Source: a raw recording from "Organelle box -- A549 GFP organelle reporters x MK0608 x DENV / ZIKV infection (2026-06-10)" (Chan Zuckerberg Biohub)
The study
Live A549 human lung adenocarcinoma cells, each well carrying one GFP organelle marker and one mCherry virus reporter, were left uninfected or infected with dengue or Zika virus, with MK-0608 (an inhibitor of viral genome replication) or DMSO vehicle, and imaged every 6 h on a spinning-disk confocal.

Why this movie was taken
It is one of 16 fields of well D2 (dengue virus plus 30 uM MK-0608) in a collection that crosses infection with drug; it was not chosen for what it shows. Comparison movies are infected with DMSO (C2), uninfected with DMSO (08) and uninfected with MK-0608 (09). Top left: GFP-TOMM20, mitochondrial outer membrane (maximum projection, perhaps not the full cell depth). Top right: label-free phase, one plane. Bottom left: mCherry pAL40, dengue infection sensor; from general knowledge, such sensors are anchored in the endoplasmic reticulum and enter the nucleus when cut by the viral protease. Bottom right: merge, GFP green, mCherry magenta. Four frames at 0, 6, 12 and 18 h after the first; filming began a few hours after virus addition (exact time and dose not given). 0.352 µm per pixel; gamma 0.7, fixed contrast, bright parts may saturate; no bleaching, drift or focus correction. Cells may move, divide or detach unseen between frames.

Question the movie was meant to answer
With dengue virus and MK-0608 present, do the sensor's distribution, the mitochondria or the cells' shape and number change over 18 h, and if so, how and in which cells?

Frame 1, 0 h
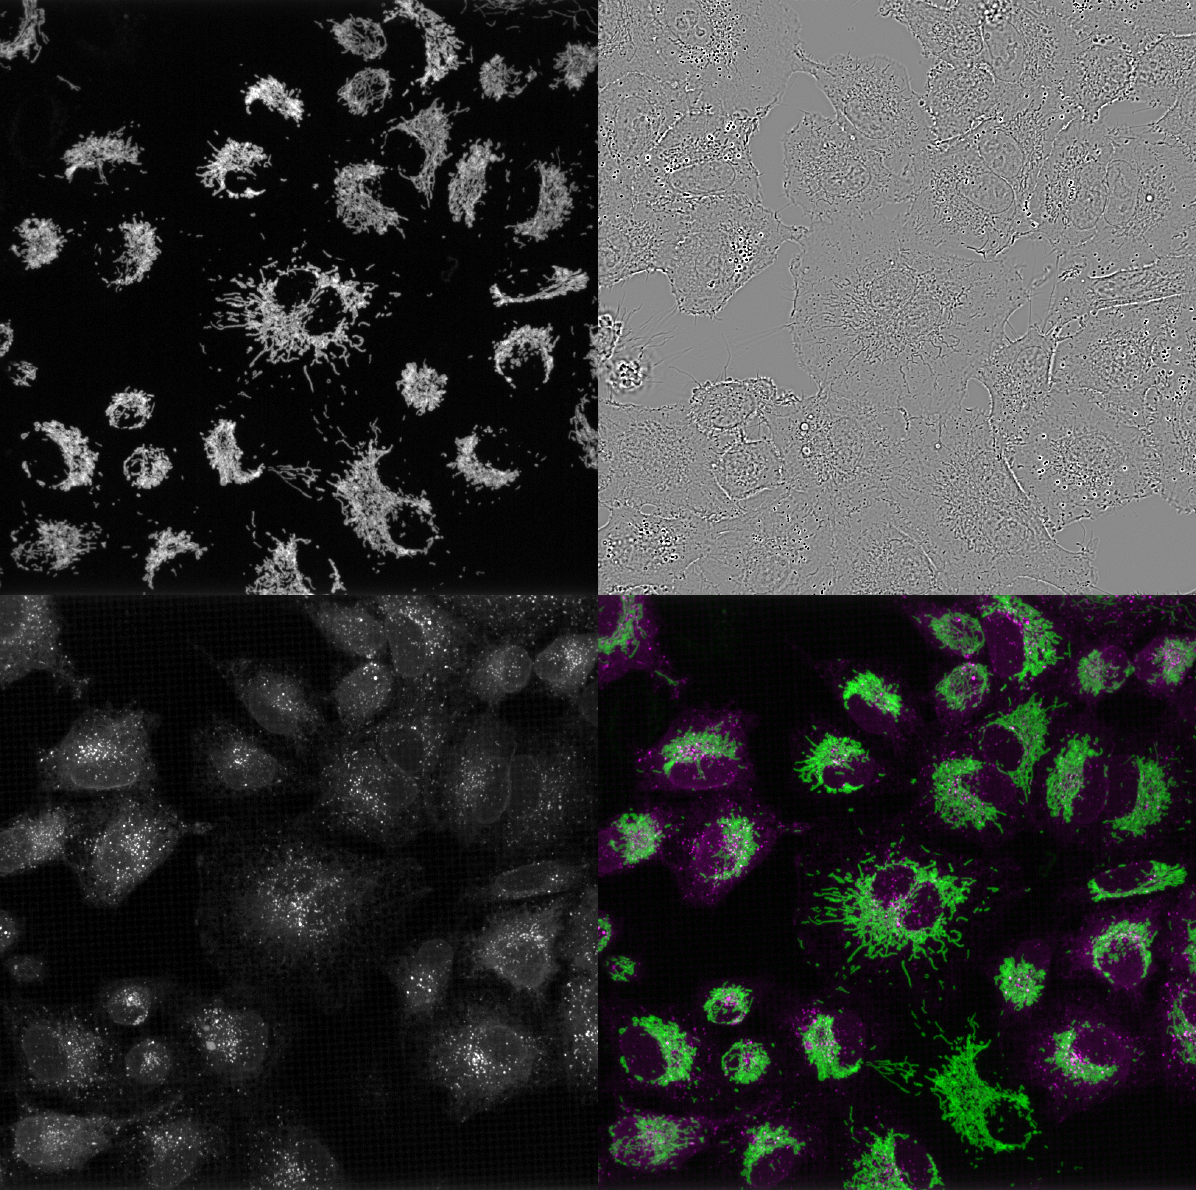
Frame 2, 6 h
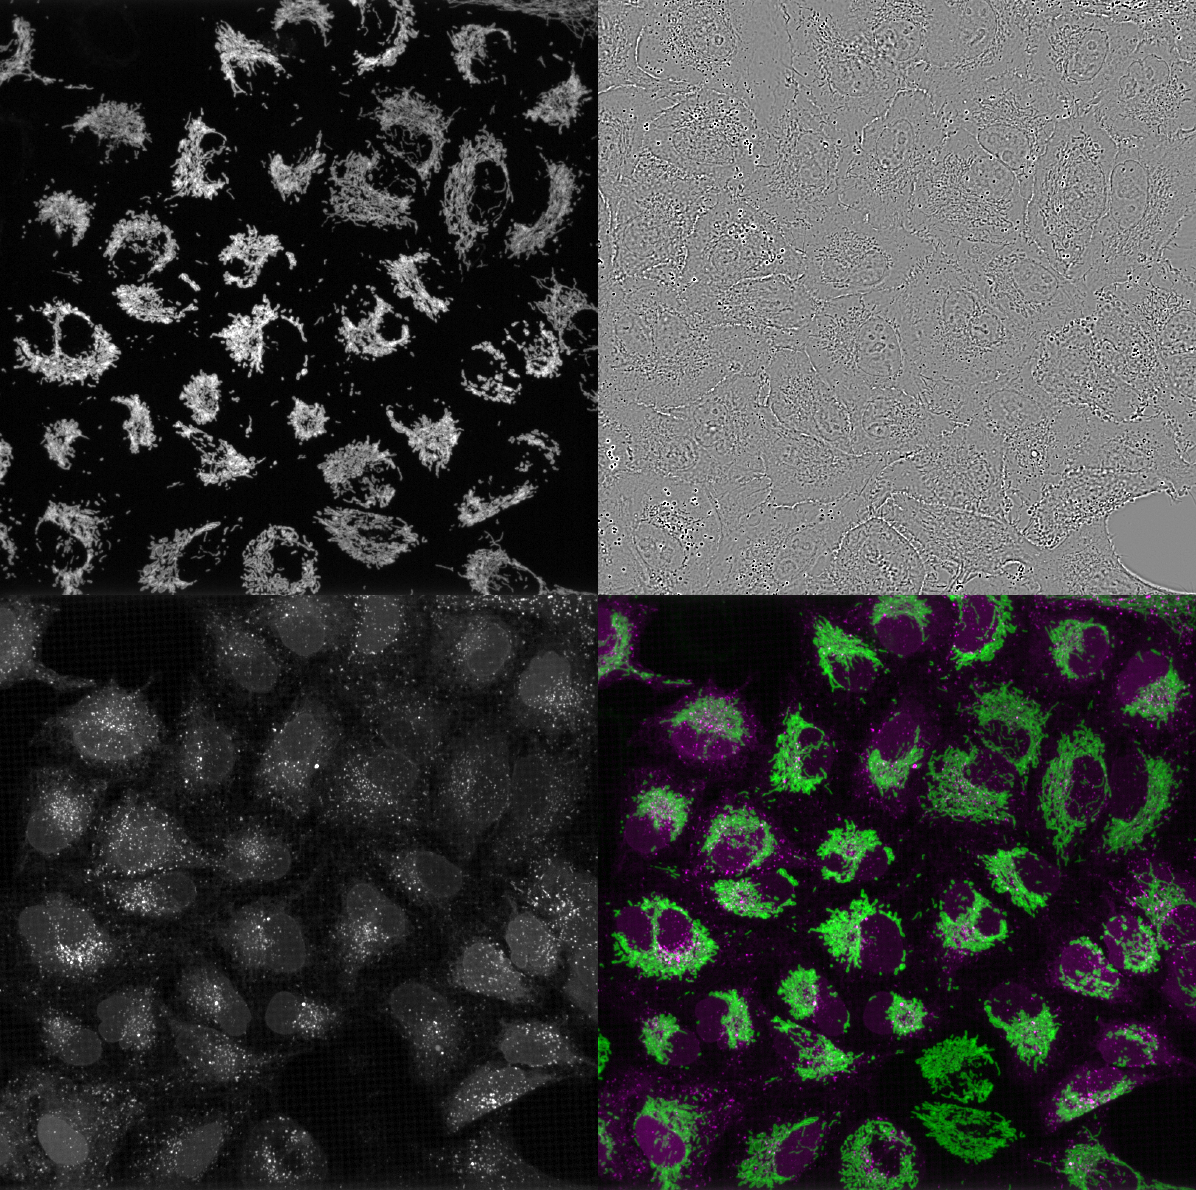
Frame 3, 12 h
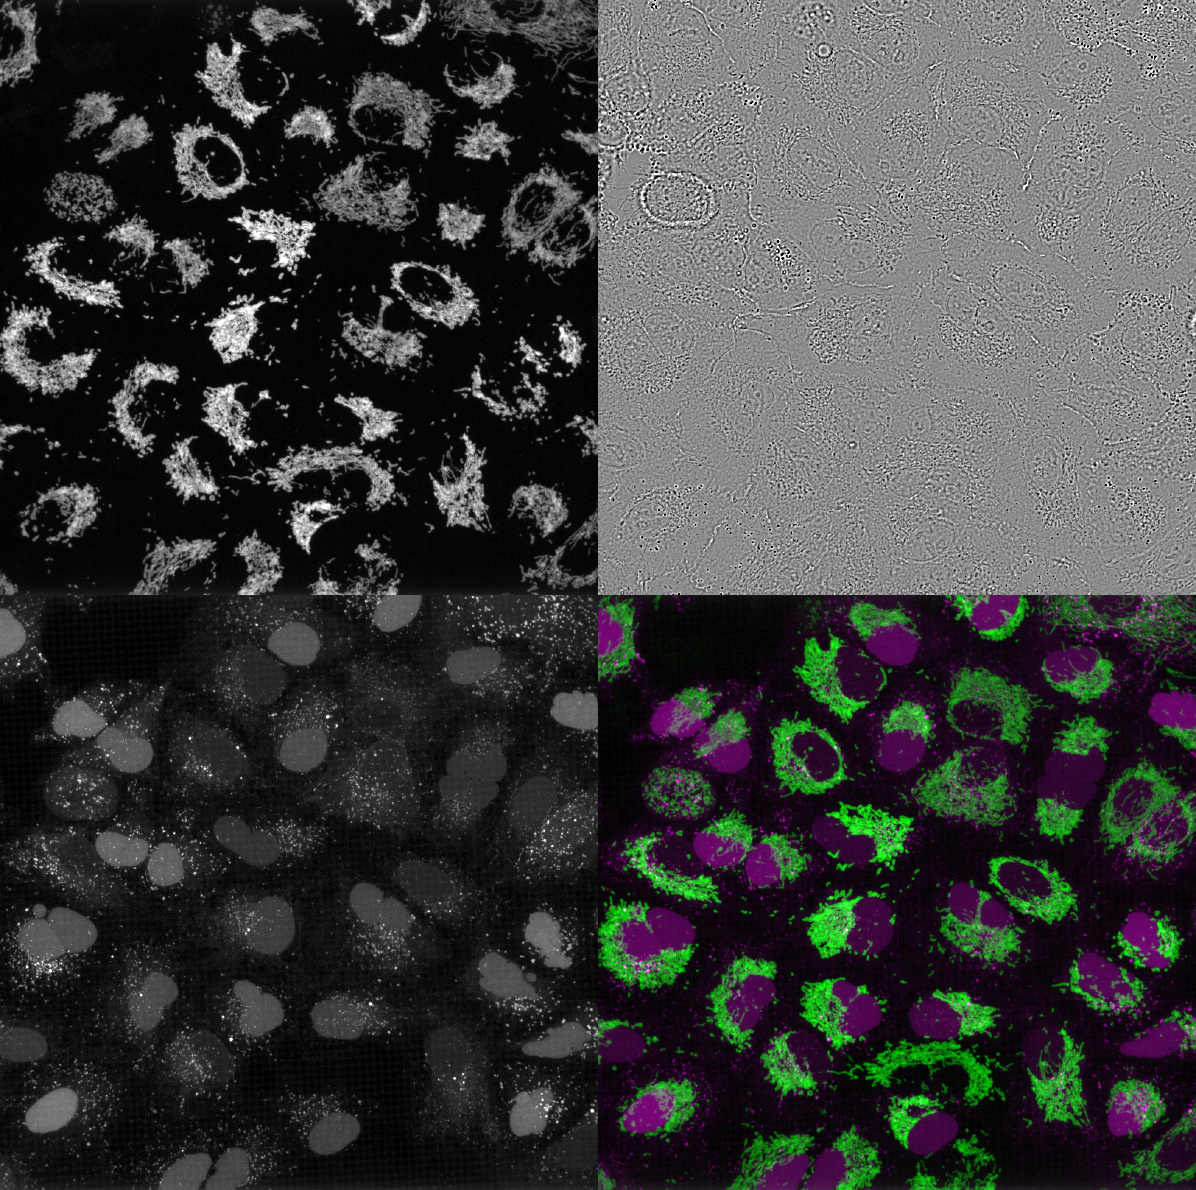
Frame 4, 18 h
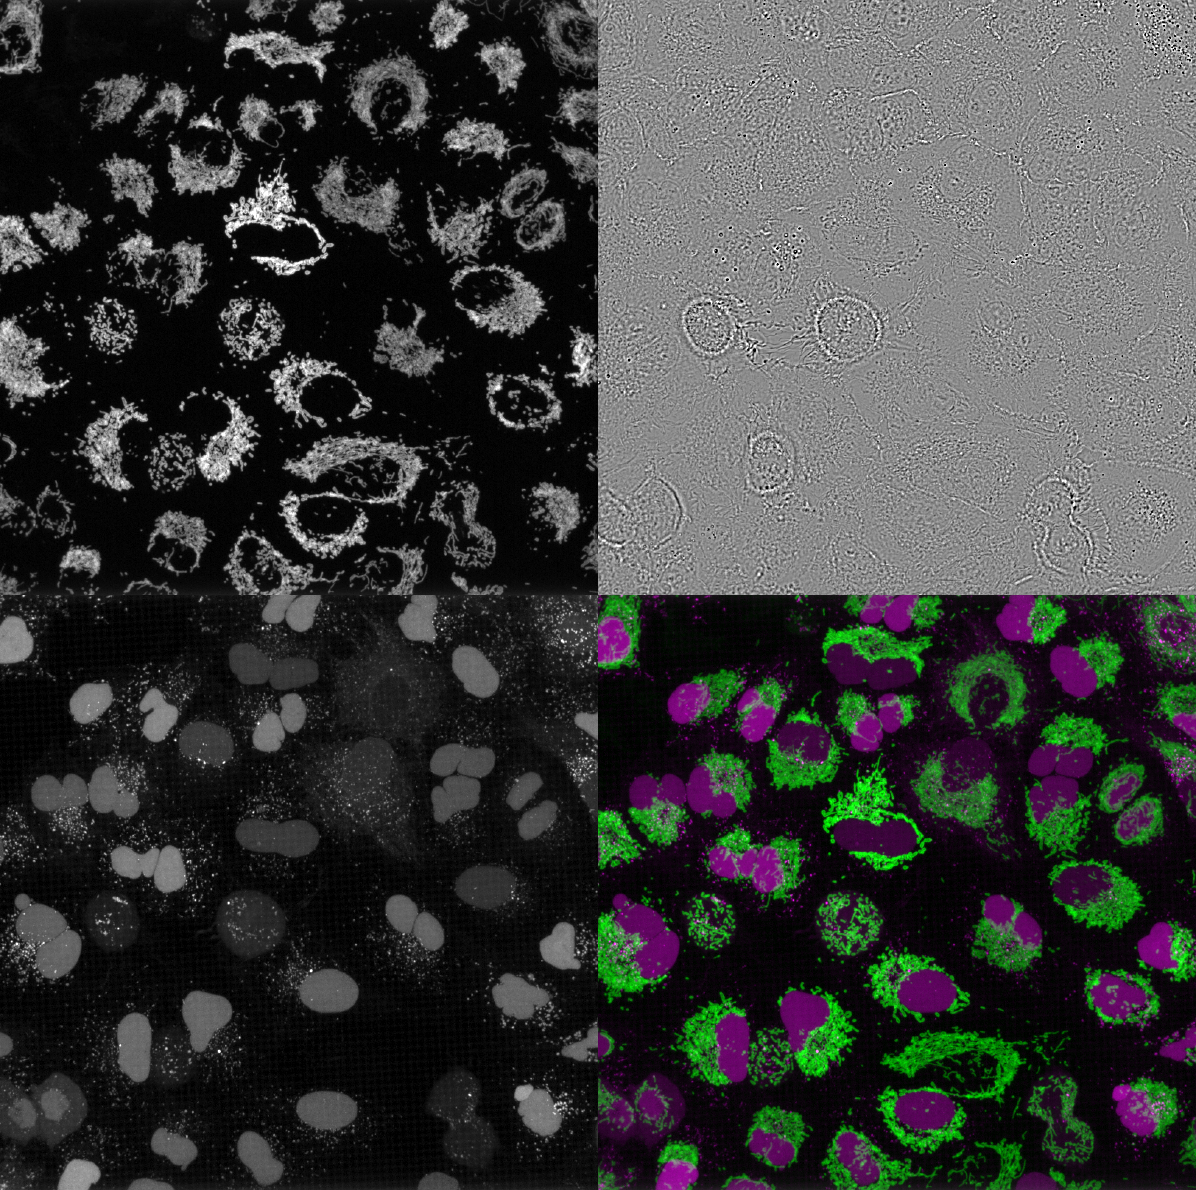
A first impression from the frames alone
Dengue sensor is released into nuclei about 6 h late, but not prevented, with 30 uM MK-0608. Frames: nuclei fill slightly at 6 h, stand sharply above cytoplasm in most sensor-carrying cells at 12 h, and brighten again at 18 h. Comparison movies, per the notes: uninfected wells with or without drug show no such shift, and infected cells without drug reach a similar stage about 6 h earlier. Knowledge: the drug targets the viral polymerase, so protease made from incoming RNA should stay limited. Inference: either residual replication escapes the drug, or a saturable, cumulative sensor turns a small protease supply into a large late signal. In the second case the sensor would overstate replication under the drug. Each condition is one well, and infection dose is unknown.

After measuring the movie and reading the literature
Dengue sensor switches late with polymerase drug
In one well of lung cells given dengue virus plus 30 µM of a drug against the viral polymerase, the infection sensor still ended up in 72 of 80 measurable nuclei by 18 h, but roughly 6 to 8 hours later than in one well given virus without the drug; whether the drug caused the delay was not tested with replicate wells.

What cannot be said comes first. There is one well per condition, no stated virus dose, and no NS3, RNA or titre, so the cause of the delay is untested here.

Dengue virus makes its protease from its own genome, so a sensor cut by that protease should stay out of the nucleus if genome copying is fully blocked. In this well it did not stay out; it was late.

Seen. In the main movie the sensor is reticular and punctate at 0 h, little changed at 6 h, in many nuclei at 12 h and in nearly all at 18 h. Over two fields of the well, nuclei at least four times brighter than their cytoplasm number 0 of 40 at 6 h, 29 of 62 at 12 h and 72 of 80 at 18 h. Two vehicle fields give 35 of 67, 77 of 85 and 93 of 100. Other mask settings change these little, and a red-only measure keeps the order. Diffuse cytoplasmic sensor halves at 15.2 and 16.2 h with drug, 5.8 and 8.1 h without. Uninfected fields stay flat, with 0 to 1 false positive per frame in the main measure. The lag is 6.7, 7.3 or 8.3 h by three readouts.

Against the first reader's wording, the slight fill at 6 h is weak on average (median ratio 2.0 to 2.3). Counts are of measurable nuclei: dividing, dim and sensor-negative cells are mostly missed, and one dividing cell was miscounted.

Inferred. A near-flat start and steep late rise suggest protease amplified late, hence replication slowed but not stopped. A pure shift fits the cytoplasmic curve better than proportional slowing, but on four time points. With drug at 18 h, nuclei remain below vehicle at 12 h (p=0.002), so it is not simply six hours. A lower virus dose in this well would give a similar shift. Irreversible cleavage probably adds to the convergence in counts, though intensities have not converged at 18 h.

Projection may bias the ratio but is shared by all movies; 6 h sampling makes the lag an interpolation.

Context. The compound's flavivirus EC50 is 5-15 µM, with antigen persisting at low dose. MK-0608 is reported active against DENV2 in A549 at a 24 h end-point, the nearest known result. A comparable sensor enters nuclei from about 8 h. Partial inhibition seen as delay is ordinary. What is left as new is a single-well time course; I found no printed one, but one likely paper was closed to me.

To decide: replicate wells, a drug dose series, NS3 and minus-strand RNA over time, and a polymerase-dead genome with this sensor.

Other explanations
1. Well-to-well difference in dose, start time or cell state, not the drug: about 20%. For: one well per condition, unstated dose, near-pure shift. Against: large, expected direction; two fields per well agree, but they share a well.
2. Sensor accumulation from a small protease supply (for example incoming RNA) as the sole cause: about 15%; more likely a contributor to the final convergence. For: cleavage is irreversible and the sensor pool finite. Against: 0 of 40 nuclei switched at 6 h, then a steep rise at 12-18 h, whereas steady low protease would give an early, shallow rise. Not excluded without NS3 or RNA data.
3. Non-viral entry, drug toxicity, bleaching, display: about 2%. Against: uninfected fields stay flat with and without drug.
4. Spread from early-infected neighbours: about 3%. Not tested; cells were not tracked.
Projection and sampling: GFP is a maximum projection, which puts mitochondria over nuclei and can drop or dilute nuclei in the N/C measure; how red was projected is not stated. The same processing applies to every movie, and the red-only area measure, which uses no GFP, shows the same order. So projection could bias N/C size but is unlikely to make the lag. Frames every 6 h make any lag an interpolation; no averaging over time was used.

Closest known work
Nearest: PMC12928577 (passages opened). MK-0608 active against DENV2 in A549 and other cells, MOI 2, antigen at 24 h. Same virus, cell type and drug; differs in using a fixed end-point, with no protease-sensor time course in the passages read. Its West Nile replicon with a dead polymerase lost over 90% of GFP, so input RNA alone gave little of that (non-cleavage) reporter. Its S1 Fig has the A549 dose curve; I could not view it.
PMC9640912 (passages opened): ER-anchored NLS sensor in DENV-infected U2OS; entry from about 8 h, half maximum about 14 h, linear rise, none in mock. No polymerase inhibitor in the passages read.
PMC4862633 (passages opened): same compound on ZIKV; EC50 values, incomplete at low dose, lost if added late, delays disease in mice. Vero cells and mice, no sensor.
PMC5850402 (passages opened): ZIKV protease GFP reporter in A549, live kinetics; no polymerase drug in the passages read.
PMC7851548 (Pahmeier 2021, DENV reporter): not in the open collection, unchecked, and the likeliest place for a related test.
Left as new: only the time course of a cleavage sensor under this drug in A549, from one well.

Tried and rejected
First segmentation by nucleus/ring contrast: rejected, because isolated whole cells scored as switched at 0 h. Stricter GFP mask: lost most unswitched cells and crashed on one field. Three mask settings then compared: counts change little. Shift v slowing: shift fits better, stage-matching shows it is not exactly 6 h; not settled. Per-cell tracking not attempted (6 h gaps). Lobed and paired nuclei occur in infected fields with and without drug; not pursued.

